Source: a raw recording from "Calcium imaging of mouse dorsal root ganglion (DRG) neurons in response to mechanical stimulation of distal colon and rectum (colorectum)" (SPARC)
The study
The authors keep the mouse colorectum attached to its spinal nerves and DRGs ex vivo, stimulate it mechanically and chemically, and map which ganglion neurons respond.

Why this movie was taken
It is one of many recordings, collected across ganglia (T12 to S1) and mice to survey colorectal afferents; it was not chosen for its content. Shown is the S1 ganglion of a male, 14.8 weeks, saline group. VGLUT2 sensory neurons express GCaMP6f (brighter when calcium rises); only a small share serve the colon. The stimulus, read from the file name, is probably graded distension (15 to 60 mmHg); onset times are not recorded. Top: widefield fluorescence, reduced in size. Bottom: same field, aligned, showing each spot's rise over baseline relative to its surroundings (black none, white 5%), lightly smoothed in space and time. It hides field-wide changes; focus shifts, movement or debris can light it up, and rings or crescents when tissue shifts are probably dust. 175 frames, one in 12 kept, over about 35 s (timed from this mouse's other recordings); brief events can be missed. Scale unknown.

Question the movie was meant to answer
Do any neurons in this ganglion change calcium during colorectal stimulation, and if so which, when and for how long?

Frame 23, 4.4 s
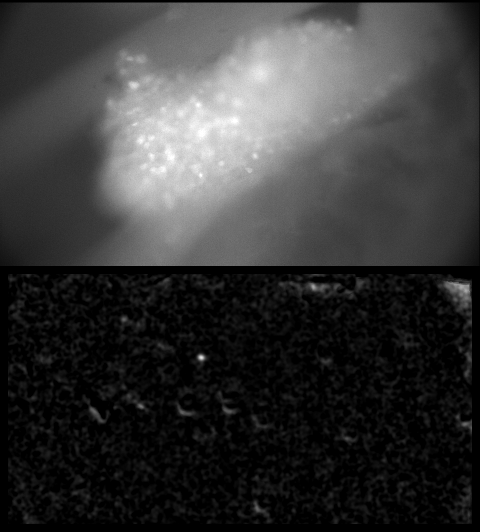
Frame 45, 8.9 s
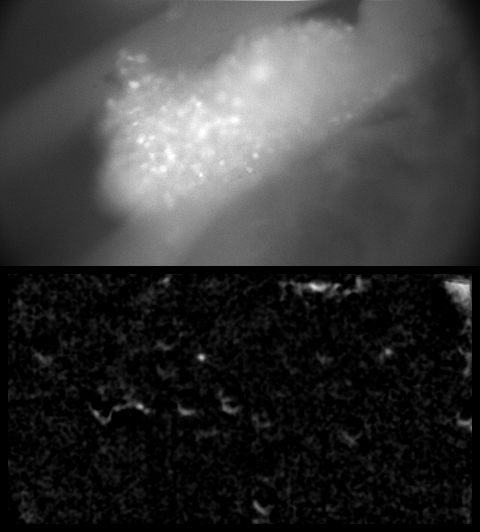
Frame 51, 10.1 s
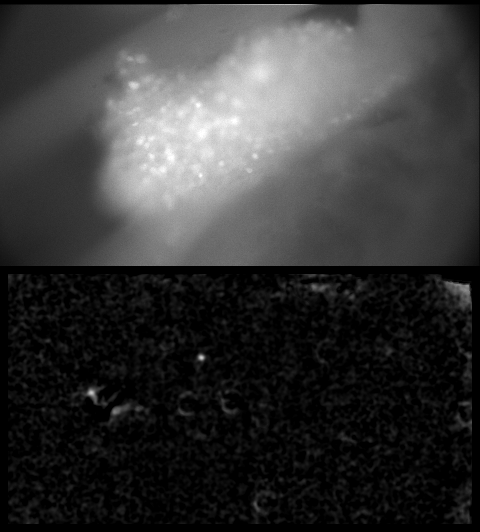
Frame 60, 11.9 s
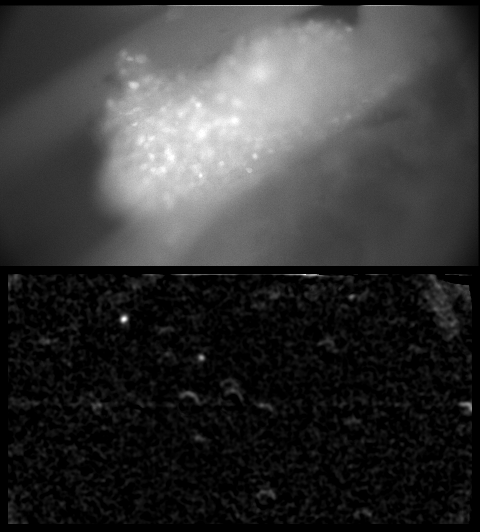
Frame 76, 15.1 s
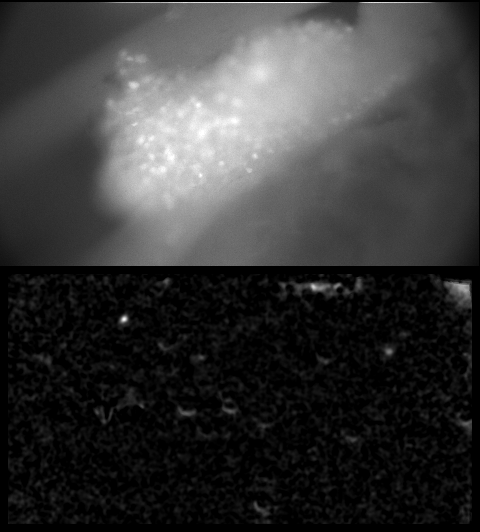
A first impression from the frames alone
One neuron answers the two weaker pulls at onset, then gives no response to the two stronger ones. Seen: this soma rises about 2% with the first pull and about 7% within about 0.2 s of the second. It holds a plateau for the whole second pull and for over a second after its release. It drops sharply as the third pull begins, fades over about 3 s and does not rise in the third or fourth pull. Known: stretch-sensitive colorectal afferents usually keep or increase their firing as pressure grows. Inference: the second step may have left the cell in depolarisation block, inactivation or fatigue, or its receptive field may have been unloaded at larger diameters. Defocus could explain part of the sharp drop. It explains less of the overall loss, because only a faint glow returned when the tissue came back to rest at about 22 s.

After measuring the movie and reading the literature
Gut-linked nerve cell quiet during strongest stretches
In one recording, one of four active nerve cells lit up weakly when the bowel was probably stretched gently and strongly at the next stretch, then faded and showed no clear new response to the two strongest stretches, but one cell seen once cannot say why, and chance spontaneous firing is not ruled out.

Three tests this claim needs could not be run: the same cell over repeated or reordered steps, the same cell without stimulation, and a recorded pressure trace. The other S1 recordings of this mouse show a different field.

Sensory neurons that serve the colon usually signal distension by firing through every pressure above their threshold. The published classes for this preparation are built on that: low-threshold cells answer all of 15, 30, 45 and 60 mmHg, high-threshold cells answer 30 mmHg and above. The claim is that one S1 neuron did the reverse.

The signal is real. Displacement shows four growing 5-s steps. The soma rises 1.7% at step 1 and adapts before release. At step 2 it climbs over about a second to 6%, and is still near 5% more than a second after release. Five of five neighbours move the other way in step 2, none of 923 grid spots reaches half its value except one touching it, at 2.5%, and 12 of 12 measurement settings agree, including deposited frames with no registration of mine.

Two parts need correcting. The rise is slower than reported. The sharp fall at step 3 is not special: part is shared with neighbours, and after correction falls as large occur at 6 s and 19 s. The cell was waning before step 3 began. A small step-3 response could be hidden in that decay. At step 4 a response like step 1 would be plain, and none is there, although events shorter than the 0.2 s sampling could be missed.

The likeliest account is an afferent driven by the first two steps that then adapted or became refractory. That is inference. Pressure rises with order in a single series, so fatigue, low-pressure tuning and unloading of the ending cannot be separated. Depolarisation block is untested by a calcium signal.

Spontaneous firing is the most serious rival. Only 1 of 4 active spots in the movie follows step starts. One of the others shows slow 3% events lasting seconds that begin within steps, another has irregular peaks, and cells in other movies are active without step timing. The target ignores the release of step 2. Two matching onsets have a chance probability of about 0.005, or about 0.02 for four spots, with a window chosen afterwards.

An L2 cell with one early event is suggestive, but its stimulus could not be timed.

The source paper does not describe such a cell in the parts read; its figures were not available. In the bladder, fibres that plateau or decrease at high pressure and history-dependent responses are in print. What is left as new is one possible colorectal case. Repeated, randomly ordered steps would decide.

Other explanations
1. Spontaneous or unrelated burst that happened to start near step 2, with a small event near step 1; about 0.3. For: in this movie (x388, y85) shows slow 3% events of several seconds beginning within steps 1, 2 and 4 rather than at their starts, and (x186, y103) peaks at about 12, 17, 21 and 25 s. The shear movie has a cell with small repeated transients, and the T13 movie has cells active at 0-7 s and at 31.5 s, after the last release. The target's event ignores release. Against: two close onset matches, about 0.02 after allowing for four spots.

2. True pressure tuning or mechanical unloading: endings slack, compressed or shielded at larger diameter; about 0.15. No direct evidence. Step order and pressure are confounded, so this cannot be separated from adaptation. Against: no return at release.

3. Depolarisation block in particular; about 0.05. Nothing in the movie measures membrane potential, and the decline starts within step 2.

4. Motion or focus hiding real step-3 and step-4 responses; about 0.05. For: neighbour contrast falls 3-4% in steps 3-4 (0.968 and 0.963) and the raw drop is partly shared. Against: neighbours change only about 0.5-1.5%, and an injected 1.8% response is recovered at step 4.

PROCESSING: the display panel's smoothing and relative scaling did not create the event, since it is in the deposited-frame panel with no registration of mine. One frame in 12 is kept, so spikes or events shorter than 0.2 s in steps 3-4 could be missed and onsets are good only to about 0.2 s. A sustained response like that in step 2 could not be missed this way.

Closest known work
Nearest: PMC4983075 (opened, parts): cat bladder afferents recorded in sacral DRG. It states that some bladder fibres decrease their firing or plateau at high pressure, and that the response depends on prior activity. Same: non-monotonic and history-dependent coding. Differs: bladder, cat, spikes, slow filling. Left as new: at most one possible colorectal case, in calcium.

PMC7991386 (opened): same preparation, indicator and distension protocol. It describes only classes that keep responding at high pressure.

PMC6513768 (opened, parts): earlier paper from the same laboratory, 791 lumbosacral colorectal afferents including S1, same four classes, no low-pressure-only class in the passages read. It gives 1-2 s GCaMP6f recovery. Fig 3B plots distension responses (caption only).

PMC13254814 (opened, parts; preprint): mouse bladder afferents, including type II that plateaus during filling, and rare units with constitutive firing inhibited by noxious stimuli; it also cites narrow-range afferents that plateau near 20 cmH2O. Differs: bladder, spikes, and type II still increases at noxious pressure.

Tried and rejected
- Global translation registration only: left a skewed residual at the target in step 3. Replaced by local registration with the target masked; the result holds either way.
- Exponential fit to the decay: unconstrained. Only slopes are reported.
- Matching the cell in the other S1 recordings: different field.
- The L2 cell (x237, y188 in 20200612) as a second low-pressure-only neuron: 6-7% event from about 5.4 s to about 10 s. Steps 1-2 cause too little tissue movement there to time. Step 1 extrapolated back from later steps falls near 5.8-6.4 s, so the event may precede it. Not counted.
- (x388, y85) as a cell answering release: it rises before release, within the steps, and falls by 0.7% at release of step 3. Not supported.
- One search call was refused because the limit was reached.

